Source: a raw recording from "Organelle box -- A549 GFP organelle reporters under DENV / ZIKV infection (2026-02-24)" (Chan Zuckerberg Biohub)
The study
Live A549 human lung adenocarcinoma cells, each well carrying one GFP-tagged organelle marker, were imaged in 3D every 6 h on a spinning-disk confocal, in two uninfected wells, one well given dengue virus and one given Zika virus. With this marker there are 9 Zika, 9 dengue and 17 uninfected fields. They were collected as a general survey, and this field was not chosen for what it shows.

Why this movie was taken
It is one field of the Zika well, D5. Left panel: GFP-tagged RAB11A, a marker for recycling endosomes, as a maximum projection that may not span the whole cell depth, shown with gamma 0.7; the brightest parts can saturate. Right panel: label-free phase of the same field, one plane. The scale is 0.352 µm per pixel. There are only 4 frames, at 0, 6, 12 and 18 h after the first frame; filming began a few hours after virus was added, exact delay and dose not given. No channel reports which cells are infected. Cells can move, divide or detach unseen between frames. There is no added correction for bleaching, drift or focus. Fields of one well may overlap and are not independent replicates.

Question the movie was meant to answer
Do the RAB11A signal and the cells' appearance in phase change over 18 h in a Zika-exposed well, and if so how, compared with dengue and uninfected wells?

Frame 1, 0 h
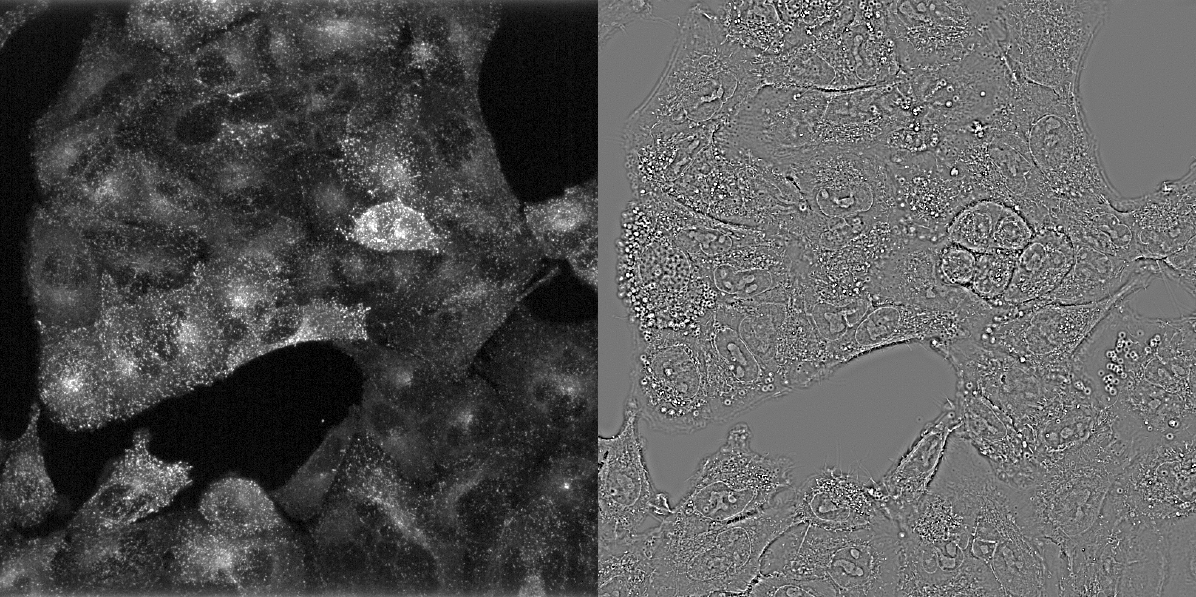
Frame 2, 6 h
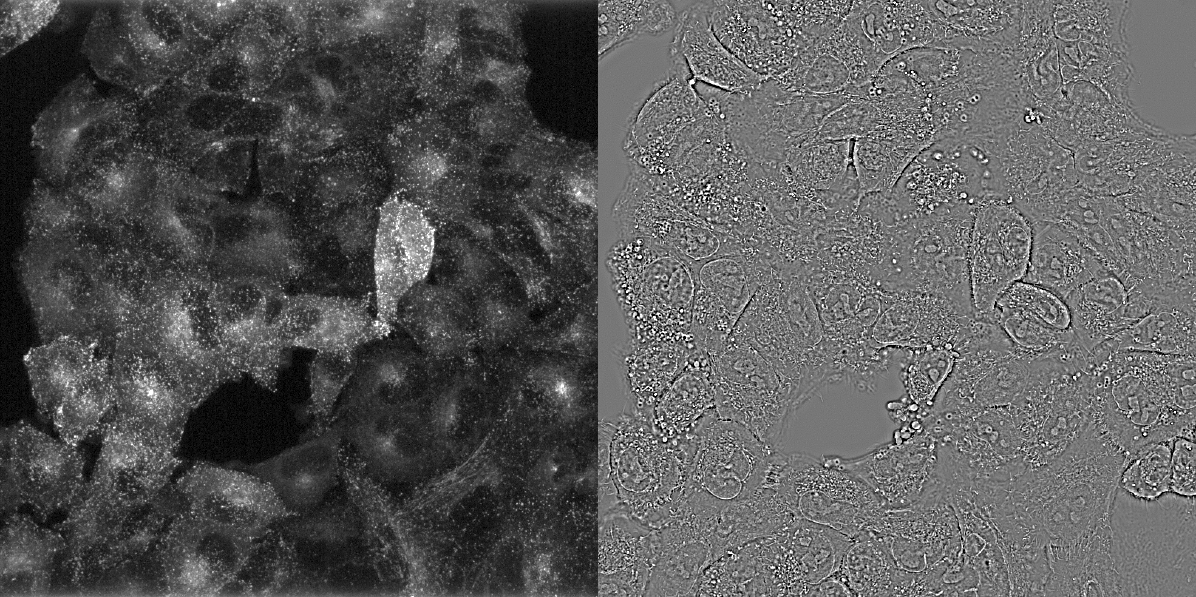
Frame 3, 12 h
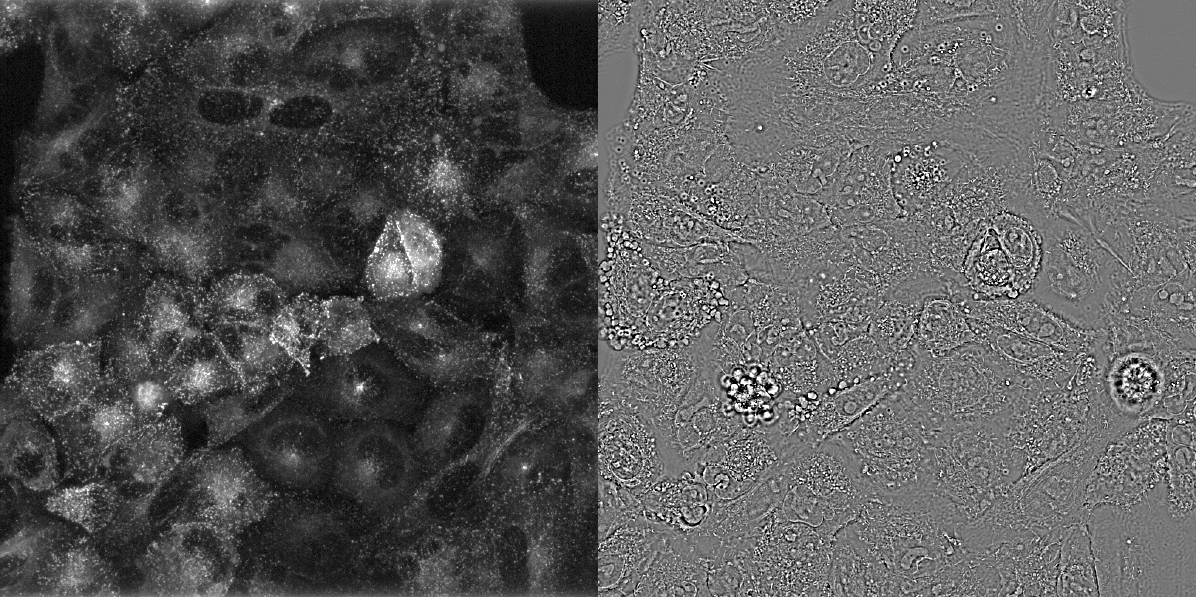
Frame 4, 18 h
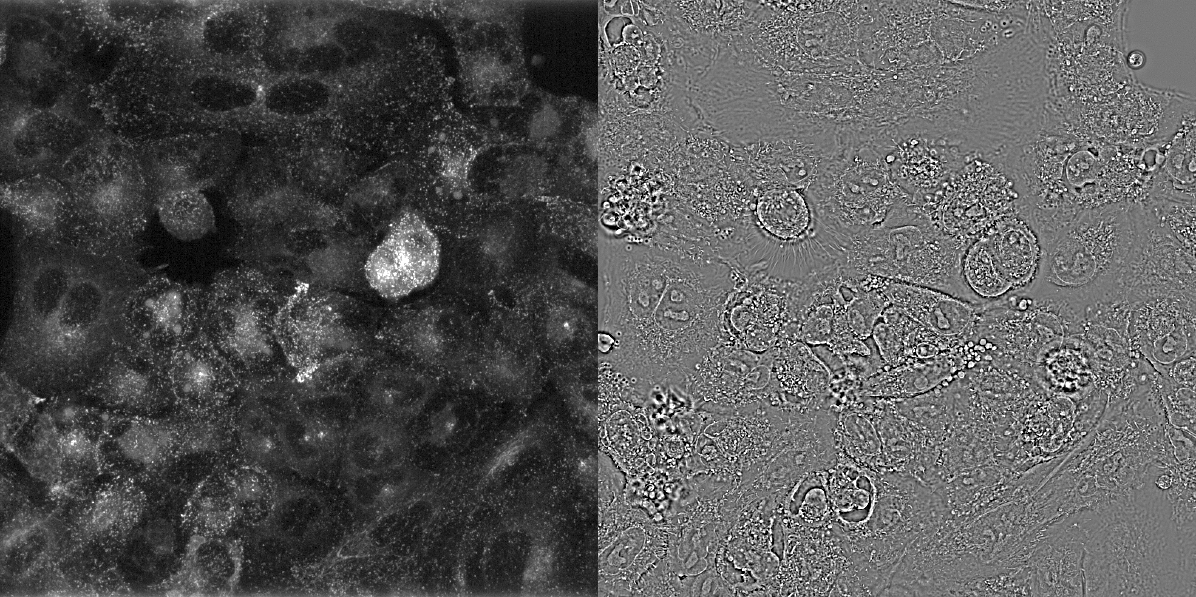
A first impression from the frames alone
Late crescent-shaped clear spaces beside nuclei or cell bodies, without a general change in recycling endosomes. Seen: sharp-edged clear crescents appear in a few cells at 12 h and in several by 18 h, while most cells keep scattered RAB11A puncta and juxtanuclear stores. By the earlier measurements, strong-contrast phase area rises in all three Zika fields compared and ends low in the dengue and uninfected fields. Known: in other cells Zika drives vacuolation of the ER. Inference: one membrane system (ER or macropinosomes) may swell while RAB11A compartments are spared. The same shapes could also be retraction clefts or the space around an engulfed cell. Virus and well effects are confounded.

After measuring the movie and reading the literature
Large clear vacuoles appear late in Zika well
By the last time point, some lung cells in three fields of one Zika-exposed well contain large, sharp-edged clear chambers, often pressed against the nucleus, that were not found at that time in two dengue and two uninfected fields; this resembles the cell swelling already described for Zika virus in other human cells.

What could not be tested comes first: no channel shows infection, no ER marker or z-stack was available, and there is one Zika well. Cause and membrane origin are therefore inferred.

What is seen is that some A549 cells in that well develop large clear chambers late in the film. In the main movie at 18 h, two neighbouring cells below the former gap carry dark crescents with bright rims around rounded bodies; six hours earlier the place held ordinary cytoplasm. The cluster above shows clear wedges, several of which could be gaps between cells. One crescent is present at lower left at 12 h.

The clearest examples are in ZIKV_5 at 18 h: a chain of smooth chambers divided by thin septa with a lobed nucleus bulging into them, and a chamber almost surrounding a cell body. ZIKV_0 shows a scalloped nucleus in a dark shell at 12 h. Septa and nuclear indentation suggest vacuoles more than retraction clefts.

Dark phase troughs at 18 h number 49, 34 and 35 in three Zika fields, against 6, 11, 3 and 9 in two dengue and two uninfected fields, but at the strictest threshold one uninfected field (3) exceeds ZIKV_5 (2). Because debris and edges enter these counts, I scored shuffled crops with labels hidden: 22 of 60 Zika-18 h crops were clear chambers, and 0 of 96 others. They represent about a dozen sites, and blinding was imperfect. A slit in one dengue field at 6 h also passed, and small round vacuoles occur in controls. Strong-contrast phase area is a poor proxy, rising in DENV_3 too.

Field-mean RAB11A is flat in the main movie, and puncta persist. In the measured ZIKV_5 and ZIKV_0 cells, lumens are dimmer than cell bodies; all measured lumens are brighter than bare gap. A maximum projection could add that signal and hide a rim, so sparing of RAB11A membranes is not shown. In the main-movie pair the signal even looks rearranged.

The best explanation is Zika-induced vacuolation. A review I opened describes extensive ER-derived vacuoles in Zika-infected cells, ending in paraptosis-like death; human myoblasts vacuolate too. The original paper was not readable. What is left as new is a live A549 example beside a recycling-endosome marker and one dengue well, which may simply lag. The phenomenon is real in these fields but largely expected.

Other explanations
1. Clefts between retracting cells, or retraction inside a still-attached thin rim (about 18% as the main cause, likely for some shapes). For: wedges in the main-movie cluster; bodies pulled back with strands in ZIKV_5 upper left, which I nonetheless scored as chambers; the DENV_3 slit. Against: septated chains against lobed nuclei, and lumen GFP above bare background, though a thin sheet over a cleft would give that too.
2. Cell-in-cell engulfment (about 4%). For: rounded bodies within shells in the main-movie pair, and a compact pair at 12 h. Against: the ZIKV_5 chamber surrounds a body where an ordinary adherent cell stood at 12 h, and chambers are multiple. Identity across 6 h is uncertain.
3. Macropinosome or endolysosome swelling (a version of the vacuole reading, perhaps 20% within it). For: a drug makes such vacuoles in A549 (PMC9267113). Against: crescents hugging the nucleus rather than round vacuoles. No fluid dye.
4. Non-viral well effect or general dying (about 7%). For: one Zika well, more debris. Against: dead or blebbing cells in other wells lack large chambers at 18 h.
5. Imaging artefact (about 1%). The phase is one plane of a reconstruction, so it cannot show closure, and dark halos at strong edges exaggerate crescents. The GFP maximum projection can fill a lumen with signal from above or below and hide a rim. Neither readily makes septated chambers with matching dark GFP zones in ZIKV_5 only late. Showing 4 frames at 6 h steps hides how chambers form.

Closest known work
Nearest opened: PMC6971992 (review, passages). It summarises Monel et al. 2017, EMBO J: time-lapse and electron microscopy show extensive ER-derived vacuoles in Zika-infected cells, ending in paraptosis-like death, with PI3K/Akt inhibitors blocking vacuole formation. Same: virus, large vacuoles, live imaging. Differs: proven infection and ER origin there. Left as new: only the live A549 example beside a RAB11A marker and one dengue well. Monel itself (PMC5470047) is not in the open collection, so I could not check whether it used A549.
PMC7508361 (passages opened): Zika in human myoblasts gives caspase-independent, paraptosis-like vacuolation. Same kind, other cell type.
PMC7697661 (abstract only): numerous cytoplasmic vacuoles by electron microscopy in Zika-infected neural progenitors.
PMC8265652 (opened for keywords): A549 supports cytopathic Zika replication and an unfolded protein response; no passage on vacuoles was returned.
PMC13288479 (opening passages): Zika replication vesicles cluster on one side of the nucleus in A549; no large lucent chambers in the passages returned.
PMC9267113 (passages opened): drug-induced, macropinosome-derived vacuoles in A549 without virus.

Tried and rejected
A low-texture, bright-rim region detector did not separate the fields and missed the visible ZIKV_5 chambers, whose interiors sit near median grey; discarded. Strong-contrast phase area was rejected as evidence for vacuoles: it rises in DENV_3 too (12.5% to 20.1%) and slightly in uninf2_5 (9.2% to 13.4%), against 17.7% to 23.5% in the main field; uninf1_7 is flat at 11%. This does not reproduce the first reader's statement that it ends low in dengue fields. Raw trough counts overstate chambers because debris and edges are included. A search for RAB11 with flaviviruses found nothing directly relevant.

